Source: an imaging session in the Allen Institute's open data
# Between flashes, deeper cells of visual cortex signal the picture that has gone

A mouse watches a photograph flash on and off, and earns water by licking when the photograph changes. Half a second of grey separates the flashes, so something in its brain must carry the old picture across the gap. In this mouse, about one neuron in twelve in primary visual cortex (V1) became active during that gap, and only after particular pictures. These cells lay mostly in the deepest third of the imaged tissue. Their own picture shut them off when it came back, and a different picture let them run on a little longer.

They belonged to a column of cortex that changed character sharply with depth. A picture excited one level about 30 ms before cells well above and below it, and one band lost half its visual signal when the mouse stopped running. The mouse itself largely gave up after 22 minutes, while its cortex went on detecting most changes.

## The circuit and the experiment

In the textbook circuit, the thalamus delivers visual signals mainly to layer 4. Layer 4 drives layers 2 and 3 above it, and layer 5 below sends output to the rest of the brain. Inhibitory neurons in every layer shape the size and timing of responses.

Here 3,780 neurons were followed in a patch of V1 400 µm wide, at eight depths from 46 to 283 µm. The mouse, a five-month-old female, made the calcium indicator jGCaMP8s in excitatory and inhibitory neurons alike, so the two cannot be told apart. The indicator was tethered to ribosomes, which concentrates it in cell bodies. Activity is given as the percentage change in fluorescence (ΔF/F). Signals were brief, halving in about 0.2 s. Each cell was sampled 10.7 times a second, and thousands of flashes together resolve average timing much more finely.

The mouse was still in training, at the stage where natural photographs replace gratings. For an hour, one of eight images appeared for 250 ms every 750 ms. The image changed 276 times in 4,796 flashes, and no flash was omitted. Fourteen changes came with free water and do not count as hits or misses. Five minutes of blank screen came before and after the task, and a short film, shown ten times, ended the session. The mouse ran on a disc about 90% of the time.

## 1. A picture arrives first at 178 µm, and later above and below

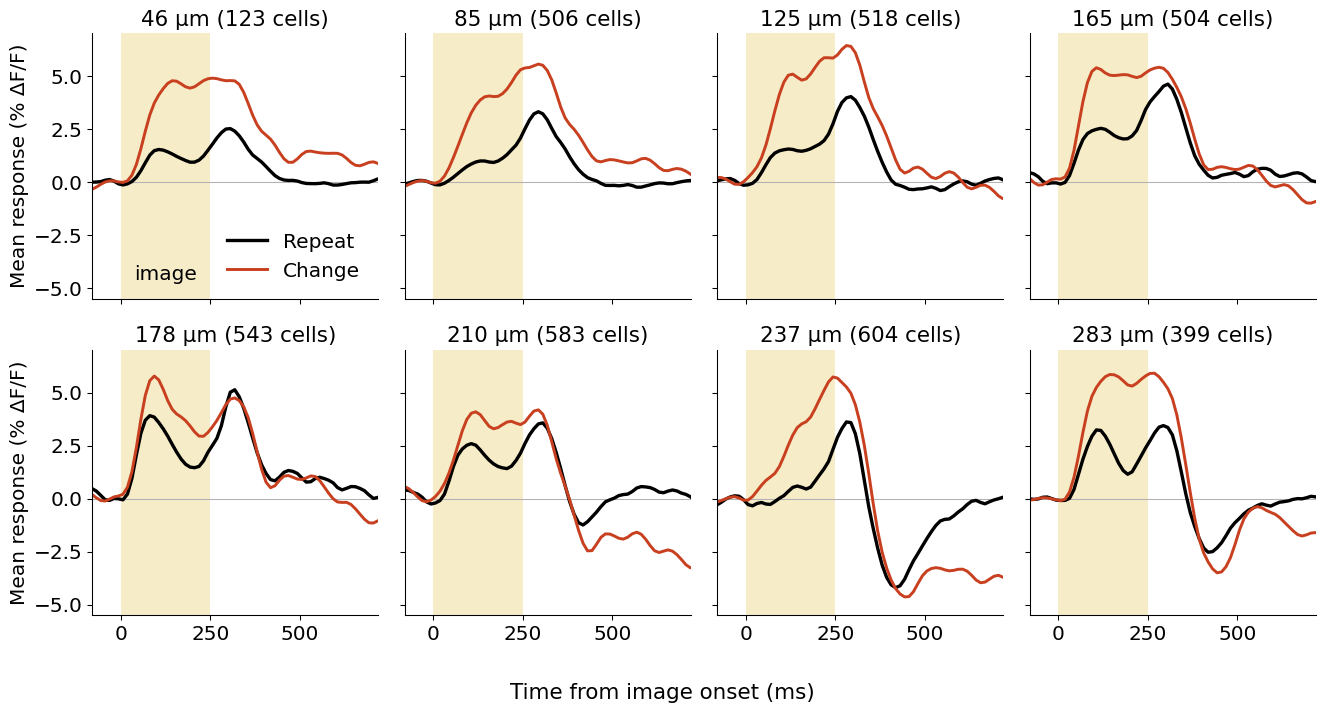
*Mean response at each depth, relative to the moment before the flash. Yellow marks the image.*

Cells at 178 µm behaved like an input layer. After a new image, their mean response was halfway to its early peak at 50 ms (95% interval 47–55 ms). Cells above followed in order, at 58 ms for 165 µm, 72 ms for 125 µm and 79 ms for 85 µm. The sparse top plane broke the order, at 68 ms. The 178 µm cells also marked both edges of a flash, with one sharp peak after the image appeared and another after it vanished.

At 237 µm the mean response needed 110 ms (101–132 ms), but it blended cells that the image drove, cells that it shut off and cells that built up slowly. The driven cells were halfway up at 79 ms, about 30 ms behind those at 178 µm and level with those at 85 and 283 µm. When the image was a repeat, rises and falls cancelled: the mean rose 0.1% between 60 and 140 ms, against 3.6% at 178 µm. Cells at 237 µm were the most active on a blank screen. About 170 ms after each image ended they dropped 4% below their starting level, then recovered through the gap.

At 283 µm the mean response was fast again (66 ms), and the cells looked different. They were fewer and larger, about 12 µm across against 10–11 µm in the dense planes above. They were also the most dependable. Their responses to separate showings of the film had a median correlation of 0.43, against 0.28 at 237 µm and 0.15 at 85 µm. The advantage held among cells with equal measurement noise.

My guess is that the fast band is layer 4, the cells at 237 µm are upper layer 5, and the large cells lie further into layer 5. However, the small, tightly packed cells at 210–237 µm would also suit layer 4, and all these depths are much shallower than usual for those layers. The cortex could be thin or compressed here, or the recorded depths too small; the same planes were also logged as 40–320 µm. No anatomical marker settles it.

## 2. In the upper cortex, a repeat drives a few cells early and most cells late

For a repeated image, the average response of the upper cortex peaked surprisingly late. At 85 and 125 µm, 71% of neurons peaked between 225 and 350 ms, taking all images together. At 85 µm the early response was only 0.7% ΔF/F and the late wave was 3.2%.

The two parts came from different cells. A given image drove only about 9% of these neurons early, and they answered even a repeat promptly, with about 15% ΔF/F. The late wave came almost entirely from the rest, which added 2–3 points on average. It was not simply a reaction to the image going off, because it had reached about 70% of its height by the time the image ended. It appeared for all eight images and, at reduced size, when the mouse stood still. It also survived removal of signal shared with the surrounding tissue.

A change greatly enlarged the early part. In the top three planes, the response at 75–225 ms rose from 1.3% to 4.3%, more than threefold. At 178 µm it rose 1.9-fold, from a higher starting point. Across all depths, 18% of neurons responded significantly more to a change than to the preceding repeat, and 0.3% responded less. One repetition removed about nine-tenths of the upper cells' extra response, even when the mouse neither licked nor stopped.

Stronger responses to changes are standard in this task. Hu and colleagues (2021) found that a network with synapses that weaken on use matched both the neurons and the errors of mice better than a recurrent network did. Such weakening, compounded from one layer to the next, could explain why the upper cells lose more than those at 178 µm. The late wave may be broad excitation emerging as an initial burst of inhibition fades. Feedback from higher visual areas is another possibility.

## 3. Gap cells carry the vanished image

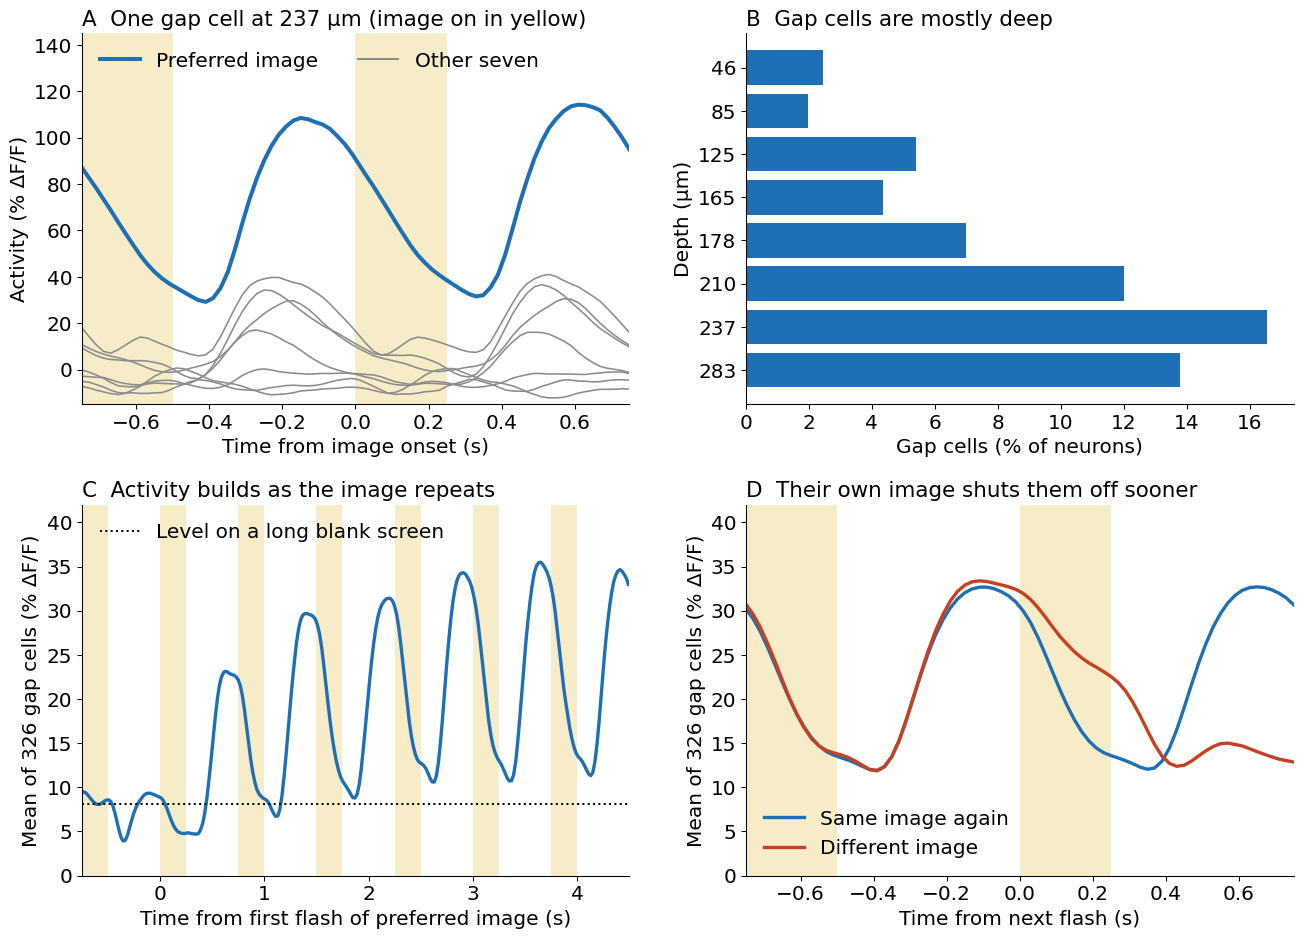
*Cells that become active after a particular image ends. C and D use changes that the mouse missed, so drinking plays no part.*

In 326 neurons (8.6%, or 5–15% with stricter or looser criteria), activity climbed after the image had gone, exceeded the level on a long blank screen, and depended on which image it had been. I call them gap cells. Each cell's preference held on separate trials, and no cell qualified when activity was paired with the wrong images. Fading calcium cannot explain a signal that rises, and a nearly equal number, 322, qualified after all signal shared with the surrounding tissue was removed.

Gap cells made up 3.6% of neurons in the top three planes and 14% in the bottom three, with a maximum of 17% at 237 µm. Every image had its own set, of 28 to 58 cells. After the preferred image they averaged 32% ΔF/F. After the other images they averaged 8%, the same as on a blank screen. About a quarter of them responded still more strongly while some other image was on the screen.

Whereas the flash response shrank with repetition, gap activity grew. It was 22% after the first flash of the preferred image and 35% after the fifth. Leftover calcium accounts for part of this, but the rise within each gap also grew, from 17 to 23 points, almost entirely by the second flash. When the task ended, the 39 cells that preferred the final image stayed active for roughly two seconds. That was a single event.

What happened next depended on the next picture. If their own image returned, gap cells fell to 14% by 150–300 ms. If a different image came, they were still at 23%. Changes between two other images added only about one point. Their lingering activity could therefore tell other cells that a particular picture has been replaced.

The simplest mechanism is rebound, a neural afterimage. An image inhibits a cell or tires its inputs, and the cell overshoots on release. In keeping with this, the first flash of the preferred image pushed gap cells slightly below their blank-screen level. Funayama and colleagues (2015) described a stimulus-selective late response in mouse V1 that lasted about two seconds after a flash. In the present task, Garrett and colleagues (2020) found ramping between flashes in inhibitory VIP cells, but rarely in excitatory cells of layer 2/3. The scarcity of upper gap cells agrees with that. The deep ones seem too numerous to be mostly VIP cells.

Nothing here shows that the mouse used this trace. It was as strong after the mouse gave up (32%) as before (30%), and it was no stronger before detected changes than before missed ones. It weakened but survived when the mouse stood still, at 20%. It looks like an automatic property of the circuit that a memory task could exploit.

## 4. The mouse gave up, and the change signal mostly stayed

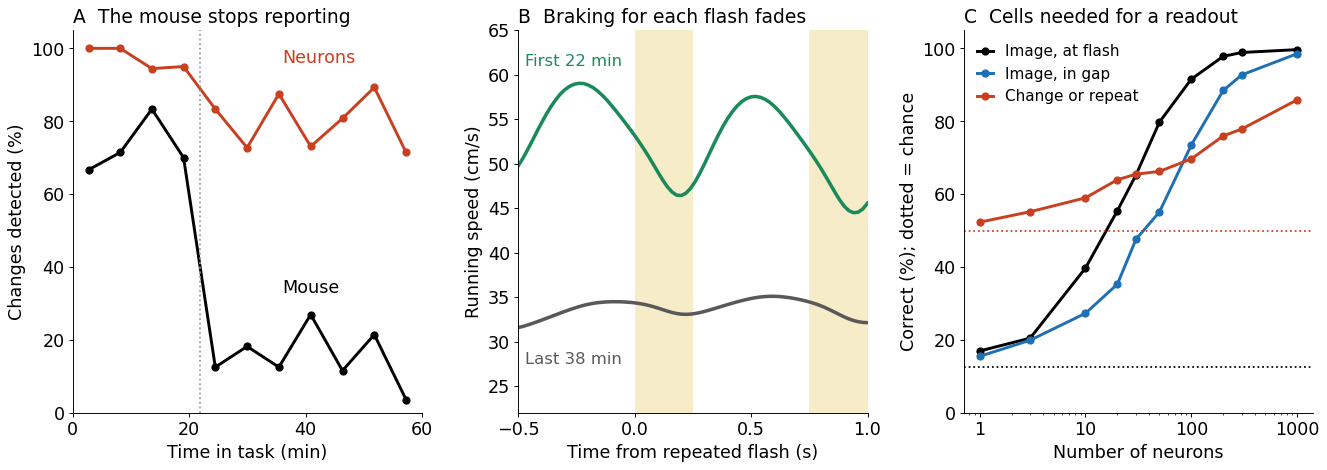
*A and B compare the early and late parts of the task. C shows accuracy on trials that the readout had not been trained on.*

For 22 minutes the mouse detected 73% of changes (61 of 84), while licking at about 14% of comparable repeats. For the remaining 38 minutes it detected 15% (27 of 178). It kept running, although its median speed fell from 49 to 29 cm/s. Satiety is a plausible cause, since it had received about 0.45 ml of water by then.

Its legs suggested that it had learned the rhythm. While working, it began slowing about 225 ms before each flash, was slowest 200 ms into the flash, and sped up again if nothing had changed. The swing was 11 cm/s. Later it shrank to 2 cm/s, and it was still about three times smaller at matched running speeds. The mouse seems to have prepared a stop for every picture. The size of the swing did not, however, predict success on individual trials.

The cortex changed much less. A weighted sum of all the neurons' activity at 75–225 ms, well before the typical lick at 550 ms, detected 98% of changes in the first period and 80% in the second. It mistook 1% and 7% of repeats for changes. It caught 142 of the 174 changes that the mouse missed. The decline is real, but engagement, running speed and slow drift of the recording all changed together, so its cause is uncertain.

Once image, speed and period were allowed for, the extra response to a change was not significantly larger on hits than on misses. In the late period, which held most of the misses, activity before the change and the early response to it each predicted the outcome modestly. They scored 0.6–0.7 on a scale where 0.5 is chance and 1 is perfect. Most misses therefore seem to be a failure to act on information that V1 had, although the state of V1 may play a part.

## 5. One band turns down when the mouse stops running

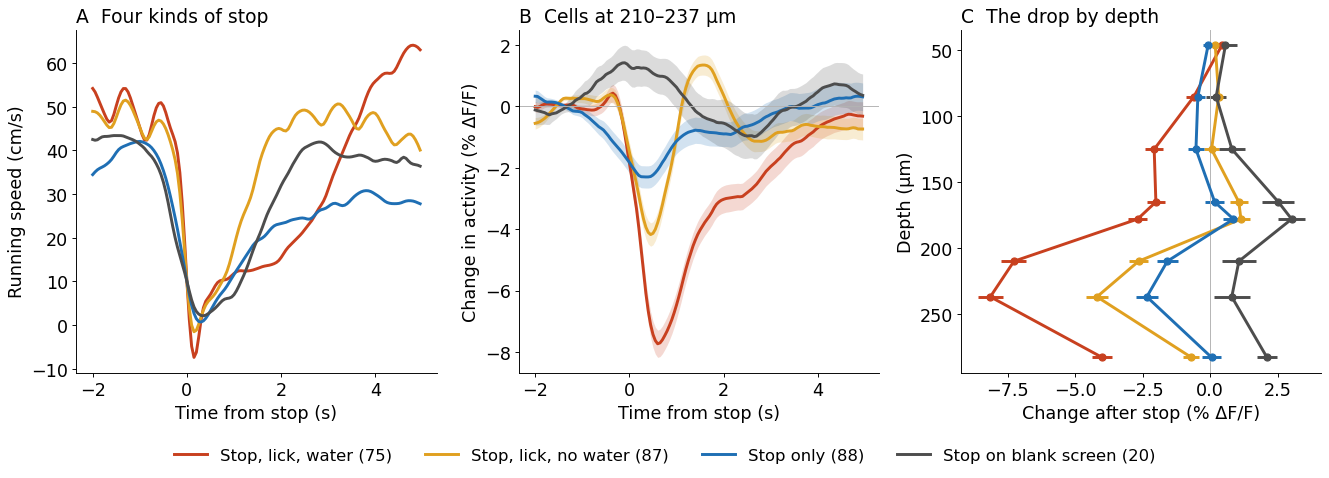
*Activity around abrupt stops, with the number of stops in brackets. Shading and bars are standard errors across stops.*

To collect water, the mouse braked from about 50 cm/s to a halt. Cells at 210–237 µm then lost 7.7 points of ΔF/F, about as much as their whole average signal above baseline. The drop occurred on 73 of 75 such stops and took about four seconds to fade. After hits, 51% of cells in this band were significantly suppressed, against 12% in the top three planes. Cells at 85 µm, imaged at the same instants as those at 237 µm, hardly changed.

The band's visual message weakened too. On the flash after a hit, its image-specific pattern had 53% of its usual strength. After a miss with continued running it had 92%. Drinking was not needed: when the mouse simply stood still without licking, the pattern fell just as far, to 54%. The upper planes kept 91% after a hit and 72% during these pauses. Movement of the brain could contribute to the drop, but raw brightness in the band fell by only about 5%, which seems too little to halve the difference between images.

The drop in overall activity did vary with the kind of stop. The band lost 3.3 points when the mouse stopped and licked without reward, and 1.9 points when it stopped without licking. Nearly all stops without licking came late in the task, however, and in that period both kinds cost about 2 points, against 5 for rewarded stops. On 12 stops during the film, with neither licking nor water, the band lost 3–4 points. On 20 stops in front of a blank screen it lost nothing, and cells at 165–178 µm became more active. The drop thus seemed to need pictures, but not the spout. Its extra depth at rewarded stops could come from the water, the longer licking or the image change.

Yogesh and Keller (2024) showed that acetylcholine input to V1 signals locomotion and strengthens responses in layer 5 but not in layer 2/3, without driving cells by itself. Withdrawal of that input would fit the depth of the drop, if the band is layer 5, and also its absence on a blank screen. It would not explain why the large cells at 283 µm kept about 80% of their pattern when the mouse stood still.

## 6. Naming the picture takes far fewer cells than noticing a change

Thirty randomly chosen neurons identified which of the eight images was on screen on 65% of flashes. One hundred reached 92%, and 300 reached 99%. Depth mattered: 50 cells at 283 µm scored 95%, whereas 50 cells from any other plane scored 66–76%. Late in the grey gap, 100 cells still named the previous image 74% of the time, although fading calcium helps here as well as gap cells.

Telling a change from a repeat was harder, despite having only two possible answers. One hundred neurons scored 70%, a thousand scored 86%, and the whole population scored 90%. The likely reason is that a change mostly adds a little to responses that already vary greatly from one image to another. The same neurons also tracked the animal's movement: 100 of them accounted for half the variance in running speed.

## 7. Few cells ignore everything, and a few are specialists

With so many trials, almost every neuron showed some visual influence. Activity followed the flash cycle in 95%, distinguished the images in 93% and repeated across showings of the film in 96%. Only seven cells passed no visual test, and six of those had hardly any clear calcium transients. After strict removal of signal shared with the surrounding tissue, at most 5% showed neither flash timing nor image preference. Neurons that never fire may not have been detected at all.

Most of these influences were weak. Only 38% of neurons had an average response that exceeded their blank-screen level by 20 points for any image. The share was 17% at 85 µm and nearly half from 178 µm down. This suggests a strong drive to a minority of cells, spread faintly to the rest through local connections, although light from neighbouring cells may supply some of the faintest signals.

A handful of neurons, five at most, responded significantly more to a change than to a repeat for every one of the eight images; which cells qualified depended on the part of the response measured. Up to three lay in the 46 µm plane, which held only 3% of the cells. One averaged 23% ΔF/F on changes and 4% on repeats. Those near layer 1 might be inhibitory neurons that pool many adapting inputs, which would turn image-specific adaptation into a general change signal.

One cell at 178 µm marked halts. It jumped from 5% to 94% at rewarded stops, and reached 59% at stops on a blank screen, so it needed neither pictures nor water. It was small, and a shift in focus could have exaggerated its signal. Finally, a cell at 85 µm averaged 5–6% through the opening blank screen, the task and the film, but 56% during the blank screen after the task. The two blank screens were the same, so this cell depended on what had gone before, perhaps through release from an hour of inhibition.

